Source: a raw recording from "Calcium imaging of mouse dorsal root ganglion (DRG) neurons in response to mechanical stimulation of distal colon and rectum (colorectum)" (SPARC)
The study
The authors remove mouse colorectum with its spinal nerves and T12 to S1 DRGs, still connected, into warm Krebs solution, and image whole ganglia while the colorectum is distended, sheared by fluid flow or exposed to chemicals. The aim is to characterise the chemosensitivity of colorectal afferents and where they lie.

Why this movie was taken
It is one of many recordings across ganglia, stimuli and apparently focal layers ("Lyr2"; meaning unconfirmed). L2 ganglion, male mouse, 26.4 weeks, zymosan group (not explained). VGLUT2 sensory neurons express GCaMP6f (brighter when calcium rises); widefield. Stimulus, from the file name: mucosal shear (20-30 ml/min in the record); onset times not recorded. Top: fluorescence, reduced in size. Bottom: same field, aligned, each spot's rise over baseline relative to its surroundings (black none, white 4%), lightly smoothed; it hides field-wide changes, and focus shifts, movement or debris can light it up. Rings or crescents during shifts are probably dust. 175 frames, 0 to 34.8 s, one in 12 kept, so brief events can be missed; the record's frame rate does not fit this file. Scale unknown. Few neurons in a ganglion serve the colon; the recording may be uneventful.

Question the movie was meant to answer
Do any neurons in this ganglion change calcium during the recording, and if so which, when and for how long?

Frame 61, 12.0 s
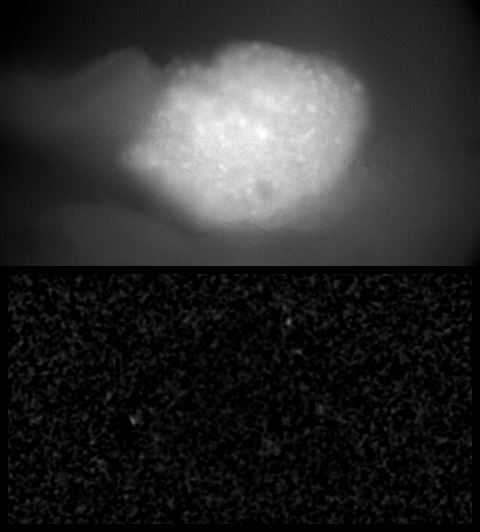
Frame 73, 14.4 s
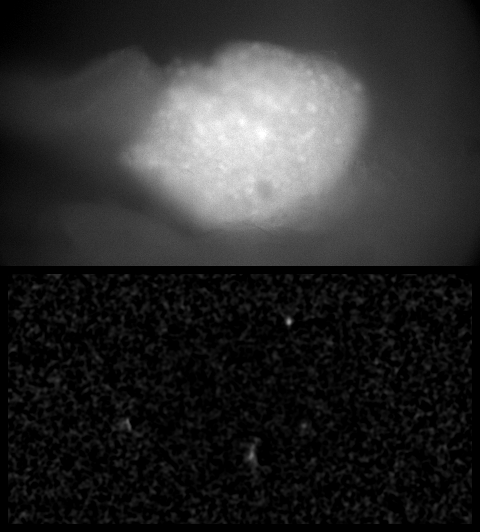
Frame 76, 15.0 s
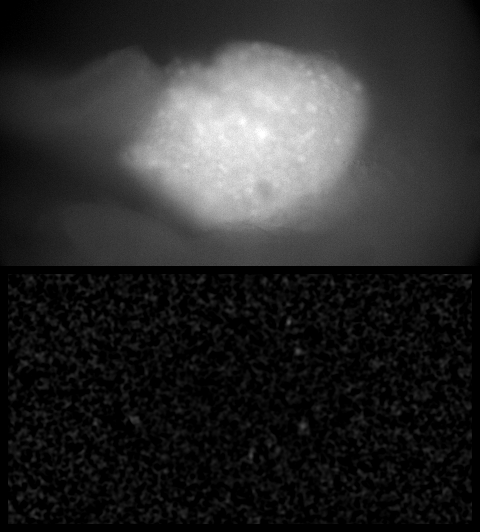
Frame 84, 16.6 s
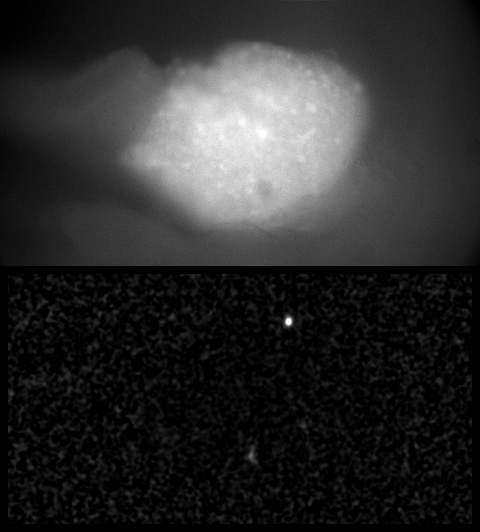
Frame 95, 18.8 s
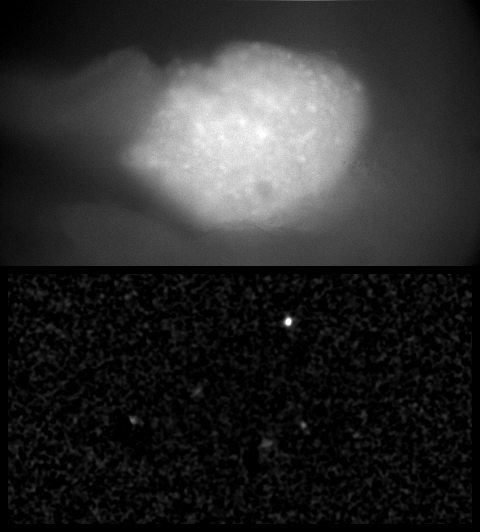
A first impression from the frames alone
The deeper neuron already flickers with its margin neighbour about 9 s before its own plateau. The sheets show a faint point at the deeper neuron's exact position at 11.8 to 12.0 s, perhaps 12.8 s, and clearly at 14.8 to 15.0 s, each time beside a weak rise or decay of the margin neuron. It is not seen at 15.8 to 17.8 s, when the margin cell is strongest, and rises for good only near 21.0 s. The summary leans toward independence because the strong onsets are nearly 6 s apart, but paired weak preludes suggest shared input (neighbouring endings, a common mechanical event) or coupling. A jump in the margin cell that does not carry the deeper cell along argues against strong direct coupling. This is inference from very weak signals.

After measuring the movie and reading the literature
One cell's faint early rises; link to neighbour unproven
In one recording, one nerve cell in a mouse ganglion shows three faint calcium rises before its large response, one while its neighbour is silent and two overlapping the neighbour's activity, and with so few events this does not establish that the two cells are linked.

What could not be tested comes first. Stimulus onset is not recorded, only one frame in 12 was available, and no blocker or receptive-field data exist. Cause and mechanism are therefore untested, and everything below concerns one pair of cells in one movie.

The faint early activity of the deeper neuron (B) is real. It has three weak rises before its plateau, at 6.0-7.8, near 12 and near 15 s, and all three have the shape and position of the plateau itself. The later two reach about 1.4% and 1.6-1.9% and survive without any smoothing in time. Movement, focus and light from the margin neuron (A) do not account for them: none of 140 control spots and none of the positions at the same distance from A brightened as much.

The link with A is uncertain. Two of B's three early rises overlap A's activity; during the first, A is silent. Both cells leave baseline near 11.6 s, giving a correlation of 0.79 up to 15.4 s, more than any shifted trace. Inside that episode the correlation falls to 0.37, and from 11 to 20.8 s it is -0.72. A then makes its largest jump while B decays to baseline. One further point favours common timing: B's plateau starts 0.4 s after a small re-rise in A. Counting rises, 2 of 4 in B match A within 0.4 s (p 0.14). Across 12 threshold and tolerance settings p runs from 0.046 to 0.50; only the loosest, which also admits many false rises, falls below 0.05. The test is weak: at 0.4 s three of four matches would have been needed.

Other recordings give little support. In one of three other L2 movies B responds while A, visible in focus, does not; in the other two neither clearly responds. One of 22 near-pair comparisons in six movies has p below 0.05, with another at 0.052, both in L6.

I favour two afferents with separate responses overlapping by chance or through ordinary stimulus timing, about equally likely. Strong direct coupling fits poorly, because A's largest rise leaves B at baseline; weak or intermittent coupling is not excluded.

The nearest opened paper, PMC7991386, describes shear-evoked activity of single neurons in this preparation, with no pair timing in the parts read. Clustered firing of adjacent neurons is known after nerve injury (PMC12140901). What remains is one example of weak rises before a larger response, not evidence for a link between cells.

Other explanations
1. Shared local input (neighbouring endings, one mechanical event). For: joint departure at 11.6 s, near-match at 21 s. Against: second hump peaks 0.4-0.6 s after A's; A's jump at 15.6 s occurs while B decays. Needs receptive-field probing; cannot be run. About 14%.
2. Coupling by gap junctions, satellite glia or cross-excitation. For: zymosan group, where it is plausible. Against: A's largest rise does not carry B; B rises without A; cells do not touch. Needs a blocker; cannot be run, and weak or intermittent coupling is not excluded. About 5%.
3. Motion, focus, bleed. Against: checks. For: a dust-like mark and another spot rose slightly at 12-13 s. About 3%.
4. Noise: about 1%; against, checks.

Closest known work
Nearest opened: PMC7991386, same lab method, preparation and shear stimulus; single-neuron responses, no pair timing in the parts read. 
PMC6513768 (opened, keyword passages): 791 colorectal afferents by class and location; no pair timing in those passages.
PMC12140901 (opened, keyword passages): clustered simultaneous firing of adjacent DRG neurons after nerve injury, never in sham; differs in injury, cluster size and synchrony.
PMC4602093 (opened, keyword passages): gut inflammation or obstruction raises glial coupling in DRG; dye and electrophysiology, not paired calcium traces.
PMC11017743, PMC5898788 (opened, keyword passages): DRG imaging, no matching result there.
PMC5017920 (Kim 2016, coupled activation): not openable; title and citation only.
Left as new: only this example of weak rises before a large one; no pairing result.

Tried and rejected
Rejected for B's rises: registration shift, focus, bleed from A, noise. Trace correlation was not accepted as proof: one shared slow step dominates it and it also passes for distant cell D. My first draft called the pairing no better than chance and counted two L6 pairs at p <= 0.05; the sweep and exact p values corrected both. Lyr1 and Lyr2 shear files do not look simultaneous: motion and brightness differ. 
Processing: the lower panel's smoothing and surround subtraction did not create the rises, since they stand in unsmoothed top-panel data, and in the plot without surround subtraction. That panel hides field-wide change. Keeping 1 frame in 12 can hide brief events and true order below 0.2 s. Widefield mixes depths, so a cell above or below B could contribute. Not runnable: full-rate traces, stimulus timing, blockers, receptive fields. Positive control met: the detector finds the obvious A, B and C events.

